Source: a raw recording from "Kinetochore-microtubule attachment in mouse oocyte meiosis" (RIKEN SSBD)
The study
The authors ask how the stability of kinetochore-microtubule attachments is regulated in space and time during meiosis I in mouse oocytes, including the roles of bivalent stretching, Aurora B/C kinase and kinetochore phosphorylation.

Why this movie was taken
It is one of several recordings of oocytes expressing an outer and an inner kinetochore marker, made at different periods of meiosis. The folder name says the first 5 h of meiosis I, but the stage at the first frame is not recorded. No drug or other treatment is stated. Left panel: confocal fluorescence, maximum projection of 17 planes 1.5 µm apart; green, Hec1-mEGFP (outer kinetochore); magenta, tdTomato-CENP-C (inner kinetochore). Right panel: transmitted light, middle plane only. 16 frames, about 19.5 min apart, 0 to 292.2 min; 0.060 µm per pixel, 27 µm field. Projection hides depth, and fast movements fall between frames. Images are smoothed, gamma 0.8, with fixed contrast per channel for this movie; a weak channel can show mostly background. Bleaching is uncorrected. Whole-field jumps are probably microscope re-centring. The recording was not selected for its content and may be uneventful.

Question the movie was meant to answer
How do the positions and spacing of the inner and outer kinetochore markers change, if at all, over this period?

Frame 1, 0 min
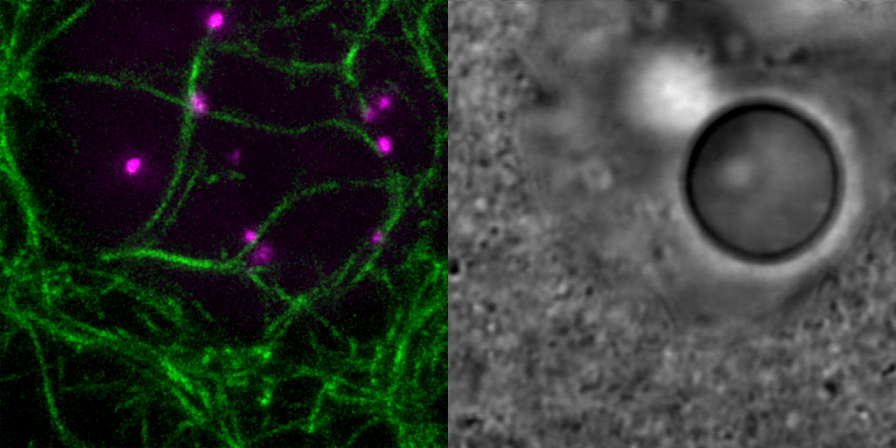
This is a mouse oocyte entering or about to enter meiosis I. Its 20 bivalents each pair two homologues, and each homologue's two sister kinetochores normally act as one unit. CENP-C sits on centromeric chromatin, while Hec1, part of the Ndc80 complex, is the outer arm that grips microtubules. After nuclear envelope breakdown, microtubules normally self-organise into a spindle without centrioles, and bivalents are stretched as attachments stabilise. The recording asks when the two markers come together and how their spacing changes.

The oocyte still has its germinal vesicle: transmitted light shows an intact, roughly 9 µm nucleolus in a smooth nucleoplasm bordered by granular cytoplasm. About ten CENP-C foci are visible, several at the nucleolar rim, as in other fully grown oocytes where centromeric heterochromatin surrounds the nucleolus. Having far fewer foci than 40 homologue centromeres suggests clustering, though some may lie outside the imaged volume.

Hec1 is not concentrated at these foci. Its signal follows a cytoplasmic filament network, probably microtubules decorated by expressed Hec1 still kept out of the nucleus. Filaments crossing the nucleus probably run over its surface, so their overlap with foci in projection is not evidence of attachment. Inner-outer spacing therefore cannot yet be measured.

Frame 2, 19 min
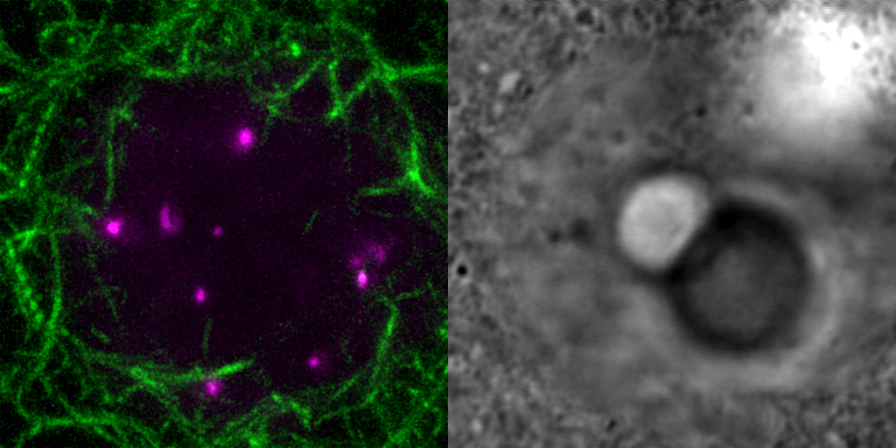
The oocyte is still in prophase arrest, or at least has not broken down its germinal vesicle. A faint soluble CENP-C pool stays inside a region a little over 20 µm wide, and the Hec1-decorated filaments stop at its edge, so the envelope still separates the two compartments. The pool is somewhat brighter than at 0 min, probably because expressed CENP-C is still accumulating in the nucleus, although depth could contribute. The nucleolus also persists and remains close to 9 µm across, so it has not shrunk much; its softer outline may come from a change of focal plane or from early loosening of its surface.

Filaments that crossed the nucleus at 0 min are now mostly at its periphery. This supports their lying on the nuclear surface, although the shifted imaging volume, microtubule turnover, or both could explain their loss from view.

CENP-C still forms roughly ten foci, several beside the nucleolus. One appears as a crescent and another as a loose group, probably clustered centromeres, perhaps beginning to separate. A single focus at the nucleolar rim overlaps Hec1 signal, but the others lack it or lie along filaments, so general outer-kinetochore loading has not begun and inner-outer spacing remains unmeasurable.

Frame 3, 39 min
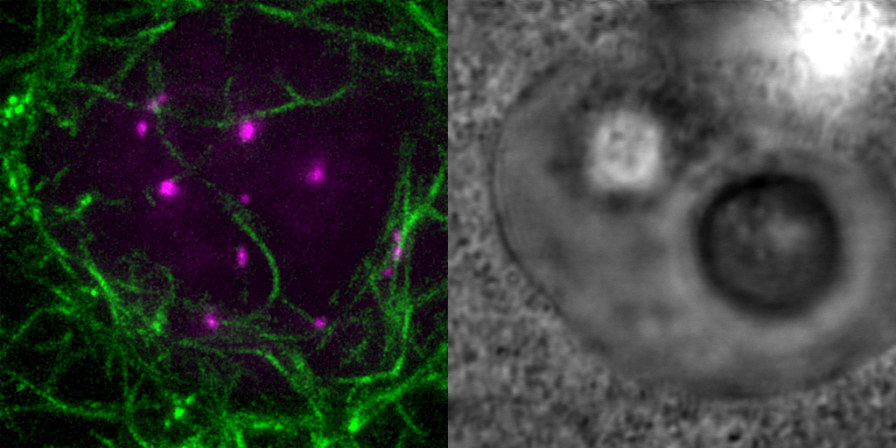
The oocyte is still held in the germinal-vesicle stage. The nuclear envelope is now seen as a smooth line against the granular cytoplasm, and the soluble CENP-C pool is still confined within it. This pool is about twice as bright as at 0 min, probably because expressed CENP-C keeps accumulating in the intact nucleus. The nucleolus persists at about 9 µm but keeps the softer edge of 19 min although the envelope is in focus, so a depth difference and an early loosening of its surface both remain possible.

Several CENP-C foci keep nearly the same arrangement and shift along with the nucleolus, so most of their displacement reflects movement of the whole nucleus or of the field. About five foci or small groups encircle the nucleolus, as expected for perinucleolar centromeres. The pale body that touched the nucleolus has separated from it by several micrometres; it may be a second nucleolar body or something overlying the nucleus.

Hec1-decorated filaments again cross the nucleus, probably over its surface. The small foci that overlap Hec1 lie along such filaments, while the brightest foci mostly lack it. This weakens any reading of the earlier overlap as outer-kinetochore loading.

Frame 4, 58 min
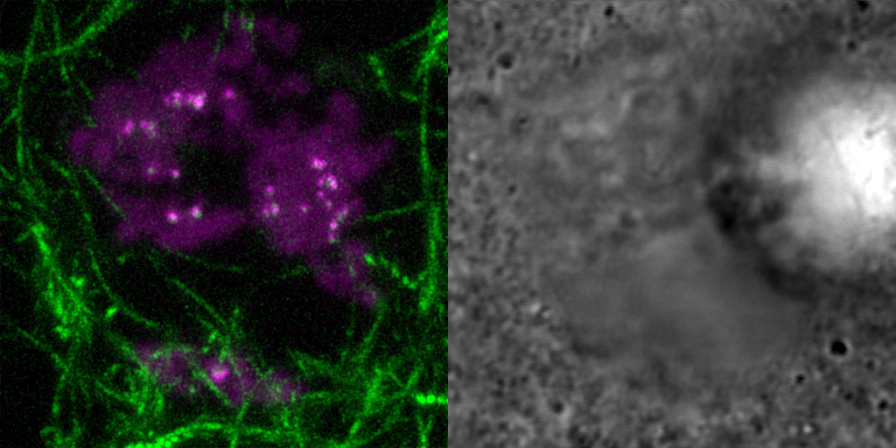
The oocyte has resumed meiosis: germinal vesicle breakdown occurred between 39 and 58 min. The diffuse nuclear CENP-C pool has almost vanished from the spaces between chromosomes, the smooth envelope line can no longer be followed in the imaged plane, and the nucleolus is no longer recognisable, although a bright out-of-focus body hides part of that area. A granule-poor patch with a fairly distinct edge probably marks leftover nucleoplasm.

With the barrier lost, Hec1 has reached the centromeres. Most CENP-C foci now overlap a compact Hec1 spot, including many away from filaments, so this is genuine outer-kinetochore loading. Roughly twenty foci are now distinguishable, many in close groups, consistent with centromeres declustering. The two markers largely coincide at this resolution, giving no measurable spacing yet.

CENP-C also coats lumpy masses, probably condensing bivalents, instead of filling the nucleus. Mitotic-entry kinase activity may promote this binding, but excess expressed protein could contribute. The largest mass encircles a gap, perhaps the former nucleolus; another lies apart among Hec1-decorated filaments. Most filaments still surround the chromosomes, with no bipolar spindle visible, and contact alone does not establish attachment.

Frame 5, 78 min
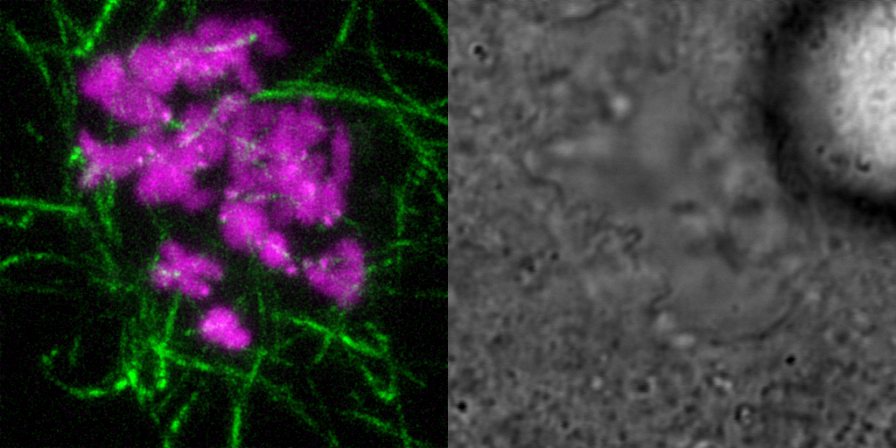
The chromosomes are condensing into individual bivalents inside the old nuclear space, while the Hec1-decorated microtubules still form a network around and over them. The diffuse, lumpy masses of 58 min have become compact, sharply bounded bodies. Several now lie clear of the main group, and the gap it encircled has largely filled. With contrast fixed, the CENP-C coat is about three times brighter. Compaction concentrates it, but more CENP-C must probably also have bound, helped by released or newly made protein or by mitotic kinases.

This coat now swamps most centromere foci, so their fading reflects lost contrast and is not evidence that kinetochores disassembled. A few small Hec1 spots remain, including a pair under 1 µm apart on a detached body, but inner-outer spacing still cannot be measured.

Hec1-decorated filaments overlap several bodies, and one thick bundle ends at the cluster. Projection prevents distinguishing entry or attachment from filaments lying above or below the chromosomes. A crumpled, incomplete outline still follows the edge of the granule-poor region, probably envelope membrane that persists after losing its barrier. No bipolar spindle is visible.

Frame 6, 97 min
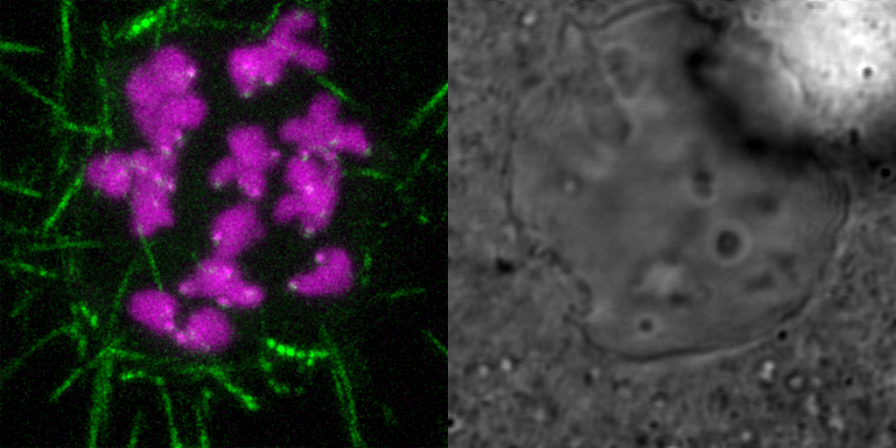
The bivalents are still condensing and are now separating, within the old nuclear space and largely without visible microtubule bundles among them. In other mouse oocytes chromosomes likewise become individual within about an hour of envelope breakdown (PMC4501430). The crowded mass has resolved into about a dozen compact, lobed bodies or small groups, some probably still overlapping bivalents. Most Hec1 spots lie at lobe tips or edges, as expected for mouse telocentric chromosomes with centromeres at their ends. Hec1 often sits about 0.1 µm to one side of the CENP-C focus, but the offset points the same way on different bodies and was already the same at 58 min, so a channel shift probably explains it; spacing remains unresolved.

A sharp, locally crumpled boundary still surrounds the granule-free region, so the envelope lost its barrier well before its membrane dispersed. Hec1-decorated filaments mostly remain peripheral, though one reaches a bivalent's tip. A diffuse Hec1 haze among the bivalents is several times brighter than outside the group, either soluble protein in the organelle-free space or microtubules too fine to resolve. No bipolar spindle is visible.

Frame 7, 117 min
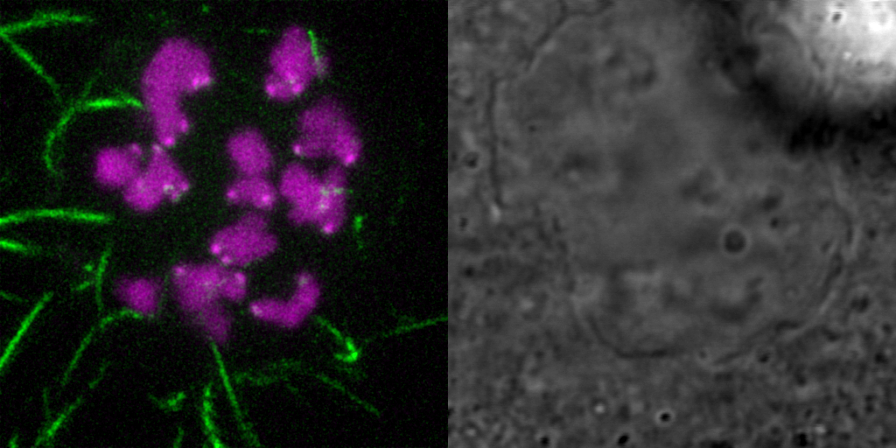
The bivalents are still compacting, and their centromeres are becoming distinct from the chromosome arms. Their bodies are smoother and more separate but keep much the same arrangement, so no strong directed movement has begun. CENP-C foci now stand out at lobe tips and edges. Because foci stay bright while the coat dims slightly, CENP-C is probably becoming relatively enriched at centromeres; bleaching alone should not raise this contrast. Several bodies carry two foci about 1–2 µm apart, perhaps homologous centromeres of one bivalent, but overlap in projection could also pair them.

Hec1 at these foci stays weak and uneven, so inner-outer spacing remains unresolved. The Hec1-decorated filaments are fewer, and several look thicker and curved, suggesting microtubule bundling, perhaps promoted by expressed Hec1. A few end at or cross outer bivalents, yet the interior is nearly filament-free and no bipolar spindle is visible. The remaining boundary looks patchier, consistent with membrane remnants dispersing, although a focus change could contribute.

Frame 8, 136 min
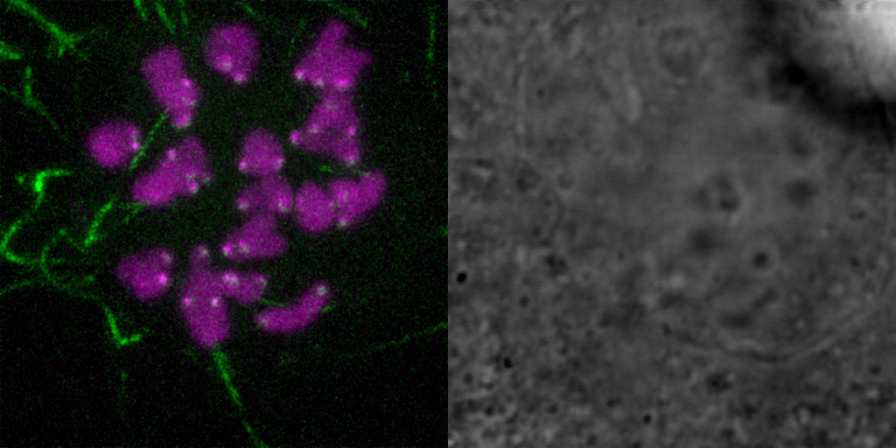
The kinetochores are maturing and the bivalents are turning their centromeres toward the middle of the group. About eleven of twelve outer bodies now hold their CENP-C foci on the inner side, against fewer than half at 97 min. This is more than chance rotation should give and suggests an early central pull on kinetochores or an outward push on arms, although no fibres are seen there. Hec1 now accompanies nearly all bright CENP-C foci, including many far from any filament, so outer-kinetochore assembly is becoming more uniform, although rotation or a depth shift may also have exposed some spots. The markers still largely overlap, so inner-outer spacing remains unresolved.

The bivalents have separated into roughly 15 rounder bodies or small groups, and their neighbours are largely preserved. Several bodies carry paired foci, and two recognisable pairs remain about 1 and 2 µm apart. If these are homologous centromeres, they are not yet being stretched.

The Hec1-decorated filaments have become thinner, shorter and often kinked, probably as cytoplasmic microtubule bundles disassemble or reorganise. One passes between two bivalents and a few reach outer ones, but the interior remains nearly free of bundles, with no spindle. Only a partial boundary arc remains clear, consistent with further membrane dispersal or a focus change.

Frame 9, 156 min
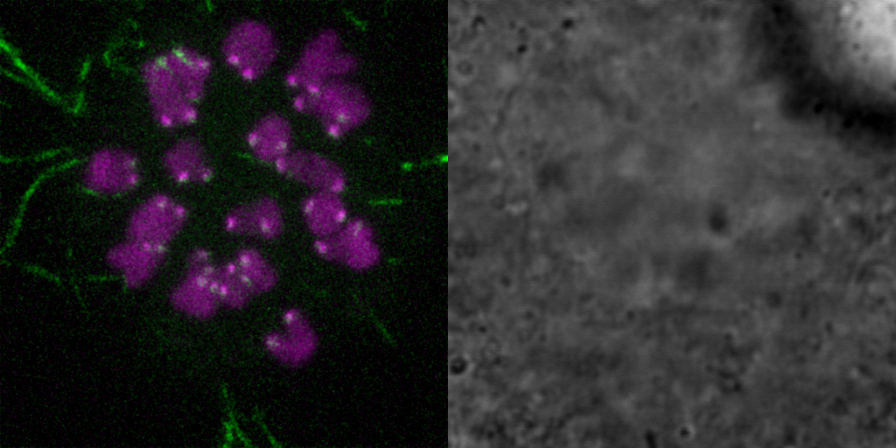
The bivalents are rearranging, opening space in the middle of the group without forming a plate or spindle. Outer bodies largely keep their neighbours and still hold their centromeres toward the middle, as at 136 min, while inner ones have shifted or rotated, and several lower bodies now crowd together with at least six centromeres close by. Early microtubule forces could drive this, but drifting or turning in depth would look similar.

Paired CENP-C foci, most with Hec1, are now clear on many bodies, typically about 1–2 µm apart, supporting their reading as homologous centromeres. One elongated body carries foci about 3.5 µm apart at its ends. A curved body already had comparable spacing at 136 min, so this does not show stretching. Inner-outer spacing remains unresolved.

The arm coat is dimmer against bright foci, extending CENP-C's relative centromeric enrichment. Hec1 haze among the bivalents is about as bright as it has been since 97 min, so it gives no sign that a central microtubule mass is growing. One short filament ends near a centromere, but thicker bundles remain peripheral. The lower boundary arc has gone, yet a faint wrinkled line roughly 10 µm long persists on one side, so some envelope membrane is still dispersing.

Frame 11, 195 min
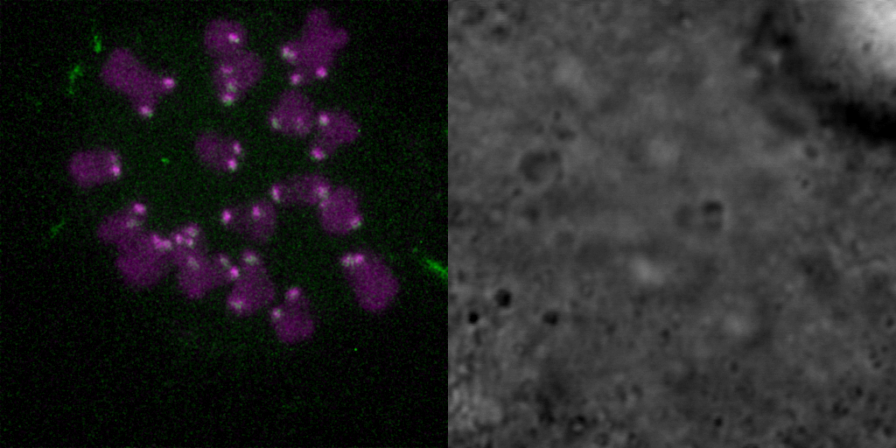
The bivalents are spreading into an uneven ring, with only a few still inside it, and most still point their centromeres inward and their arms outward. This orientation has changed little since 136 min, so the ring forms among bivalents that had already turned. In other mouse oocytes, chromosomes begin to gather into a prometaphase belt about 2 h after envelope breakdown (PMC4501430), close to the timing here; a central microtubule mass pushing arms outward is a probable cause. Here that mass can only be inferred: Hec1 haze is several times higher among the bivalents than outside, but it has not increased since 97 min and no spindle fibres or poles are resolved.

The thick peripheral Hec1-decorated bundles persisted at 175 min but are nearly gone by 195 min. Their microtubules may have disassembled or been recruited centrally, although some could have left the imaged volume.

The upper-left bivalent's two centromeres, about 2 µm apart, project from its arms, perhaps under early pulling. The elongated body's foci stayed near 3.7 µm at 175 min and then shortened to about 2.9 µm in projection, so general stretching is not shown. Hec1 still largely overlaps CENP-C, leaving inner-outer spacing unresolved, while the arm coat keeps dimming around bright centromeric foci.

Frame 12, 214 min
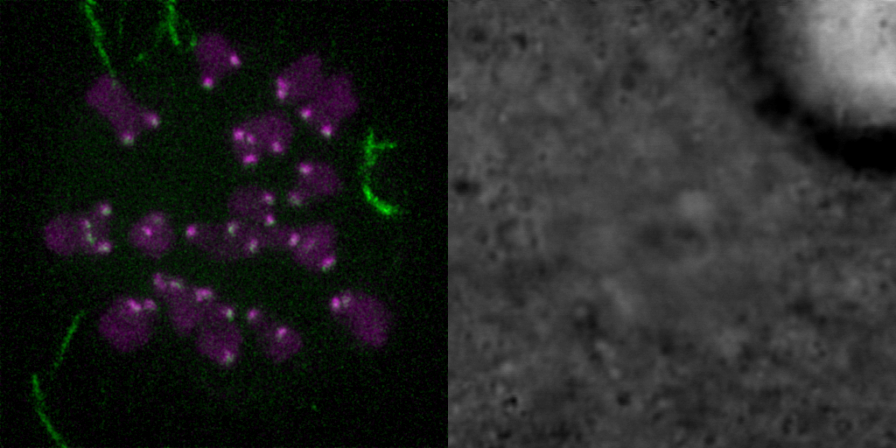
The bivalents are still rearranging inside a loose, uneven belt; no plate or spindle has formed. The crowded lower-left group has opened into separate bodies, while several interior bivalents now lie in a rough row. Outer bivalents still mostly point their centromeres inward, as at 195 min, so this orientation outlasts the shuffling. That suggests sustained forces from a central microtubule mass, though fibres remain unresolved there.

Some CENP-C foci, most with Hec1, project slightly beyond their arms, consistent with local pulling. Yet the upper-left bivalent's foci remain about 2 µm apart, so general stretching is still not evident, and inner-outer spacing stays unresolved.

Long Hec1-decorated bundles are again visible around the group. Their near-absence at 195 min therefore does not show lasting disassembly or recruitment; movement into the imaged volume or regrowth could restore them. One meets the upper-left bivalent's arm end, away from its centromeres, so it is unlikely to be a kinetochore attachment.

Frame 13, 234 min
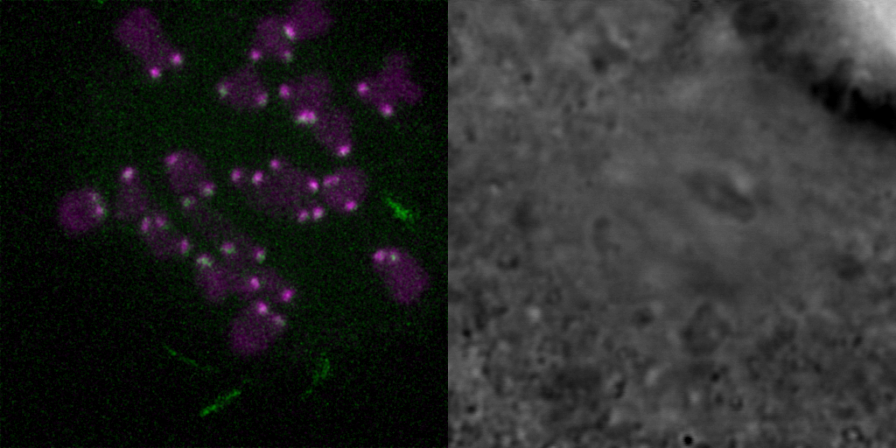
The bivalents are reorganising from a loose belt into two uneven groups, an upper cluster and an oblique lower band, with Hec1 haze in the gap between them; there is still no plate. The outermost bivalents moved by different amounts relative to one another, so field drift alone cannot explain this. They still point their centromeres inward, suggesting continued force from a central microtubule mass. A smoother, granule-poor zone supports this, because spindles exclude organelles in other oocytes, but refocusing could also expose it.

Roughly 35–40 CENP-C foci are now distinguishable, near the 40 homologue centromeres expected, although projection makes counting uncertain. At least two bivalents, one in each group, carry foci at opposite ends, about 2.4 and 2.8 µm apart and tilted the same way, consistent with early bi-orientation or simple rotation. The upper-left pair is only about 1.5 µm apart, so stretching is not general. Hec1 still largely overlaps CENP-C, leaving inner-outer spacing unresolved.

Peripheral Hec1-decorated bundles are shorter and fewer again, so this population fluctuates in view, through turnover or changing position.

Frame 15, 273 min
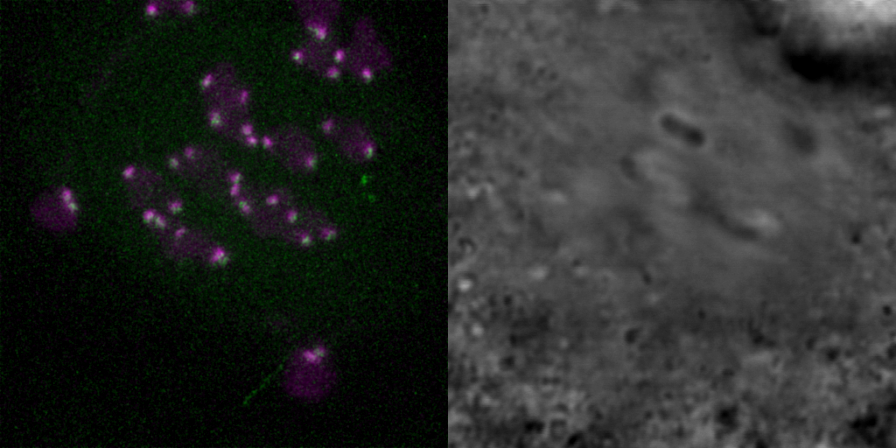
Many bivalents are turning onto a shared axis, the best evidence so far that the microtubule mass has become bipolar. By 253 min several inner and right-hand bivalents carried CENP-C foci at opposite ends along nearly parallel lines, and at 273 min several still do. In transmitted light the middle-plane bivalents become slender rods lying along the same axis. This supports early bi-orientation over chance rotation of the few bivalents noted at 234 min. Poles and fibres are unresolved, so the spindle remains inferred, but Hec1 haze at the centre of the group has risen by about a quarter since 234 min while staying flat outside, as if microtubules were gathering there, within granule-poor cytoplasm.

These foci are about 2–3 µm apart, mostly wider than the earlier 1–2 µm pairs. Pulling has probably begun, though rotation into the imaging plane contributes, and spacing did not grow after 253 min.

Alignment is incomplete: the bivalents are staggered, without a plate, and outlying left and lower bivalents still hold both centromeres on the side facing the group. Hec1's offset does not reverse consistently between opposite ends, so inner-outer spacing stays unresolved.

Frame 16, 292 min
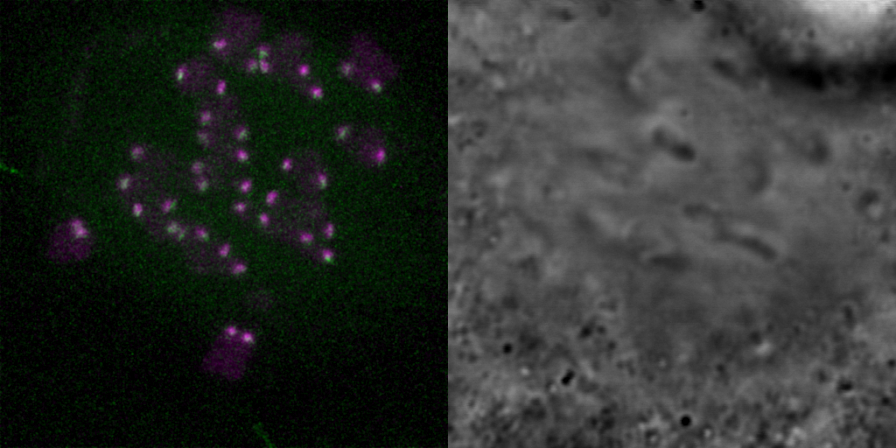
The oocyte is extending a shared axis through most of its bivalents, strengthening the case for a bipolar microtubule array. Many CENP-C foci now form plausible pairs along nearly parallel lines, including about four bivalents stacked side by side in the centre. More slender rods lie near this axis in transmitted light, and Hec1 haze at the centre has brightened again. Neighbouring bivalents shifted by different amounts, so the group rearranged as well as drifted.

These pairs are about 2–3 µm apart, averaging 2.5 µm, and the recognisable right-hand pair stayed near 2.7–2.8 µm. Orientation is therefore improving without clear further stretching, although pairing in projection is uncertain. There is still no plate, and poles and fibres remain unresolved.

The lower outlying bivalent, if it is the same one, shifted about 4 µm sideways and lies closer to the group. Its two centromeres, now resolved about 1 µm apart, still face inward, so it is probably not bi-oriented.

Hec1 accompanies nearly all foci without a consistent outward offset. Over the movie, homologous centromeres became oriented and moderately separated, while inner-outer kinetochore spacing remained unresolved.

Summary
In meiosis I, each bivalent must attach its homologues to opposite spindle poles. CENP-C marks the centromere, and Hec1 assembles the outer, microtubule-binding kinetochore on it.

From 0 to 39 min the germinal vesicle kept roughly ten clustered CENP-C foci, and a soluble CENP-C pool that doubled, apart from Hec1, which decorated surrounding filaments, probably microtubules. By 58 min nuclear envelope breakdown had let Hec1 reach most centromeres, while CENP-C also coated condensing chromosomes. Membrane remnants outlasted this loss of barrier, still visible in part at 156 min. Bivalents compacted and separated between 78 and 136 min, and Hec1 loading became more uniform.

By 136 min most outer bivalents had turned their centromeres inward, and they kept this orientation as they spread into a loose belt by 195–214 min, suggesting forces from a central microtubule mass. From 253 to 292 min many foci formed pairs along a shared axis, bivalents appeared as parallel rods and central Hec1 haze rose, supporting bipolar spindle formation and early bi-orientation. Fibres and poles were not resolved, attachments were not tested, and at 292 min there was no plate; at least two outlying bivalents still lacked bi-orientation.

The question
The movie answers this partly. Marker positions changed clearly: Hec1 and CENP-C were mostly separate at 0–39 min, together at most centromeres by 58 min, and still together at 292 min. Centromeres went from clusters to pairs on individual bivalents (117–156 min), mostly facing inward from 136 to 234 min, and then to aligned pairs (253–292 min). Plausible homologous pairs widened from typically 1–2 µm to 2–3 µm (average about 2.5 µm), without further growth after 253 min. Rotation and uncertain pairing in projection prevent calling all of this stretching.

Inner-outer spacing within a kinetochore is not answered. The markers sit about 0.1 µm apart in the same direction from 58 to 292 min, whatever the bivalent's orientation, so this is probably channel misalignment. With it removed, Hec1 in clear end-to-end pairs lies on average only 13 ± 11 nm (standard error) outside CENP-C per kinetochore, not distinguishable from zero.

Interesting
1. CENP-C coated whole chromosomes after envelope breakdown, then faded from arms roughly fivefold from 78 to 292 min while centromeric foci stayed bright. Two other oocytes of this series show the same coat and fading. Excess protein may bind chromatin transiently before centromeric enrichment. The enrichment is fairly certain, its cause is not. Test endogenously tagged CENP-C, an expression series and FRAP.

2. Hec1-decorated filaments dwindled, with fluctuations, from 58 to 195 min, while Hec1 haze among the bivalents stayed flat from 97 to 214 min and rose by about half only from 234 to 292 min. The filaments' loss therefore did not feed the haze directly; the later rise may mark spindle microtubules gathering. Confidence is moderate, because filaments can leave the imaged volume and haze may include soluble Hec1. Test with a tubulin marker over the whole oocyte, and with low or endogenous Hec1 expression.

3. Two outlying bivalents at 292 min kept both centromeres facing the group and a modestly brighter CENP-C arm coat than central bivalents. They may be late to bi-orient, with less stretched, denser chromatin. Orientation is fairly certain; the brightness link is tentative, since depth or overlap matters. Test by 3D tracking with a DNA stain, and cold-stable microtubule fixation.

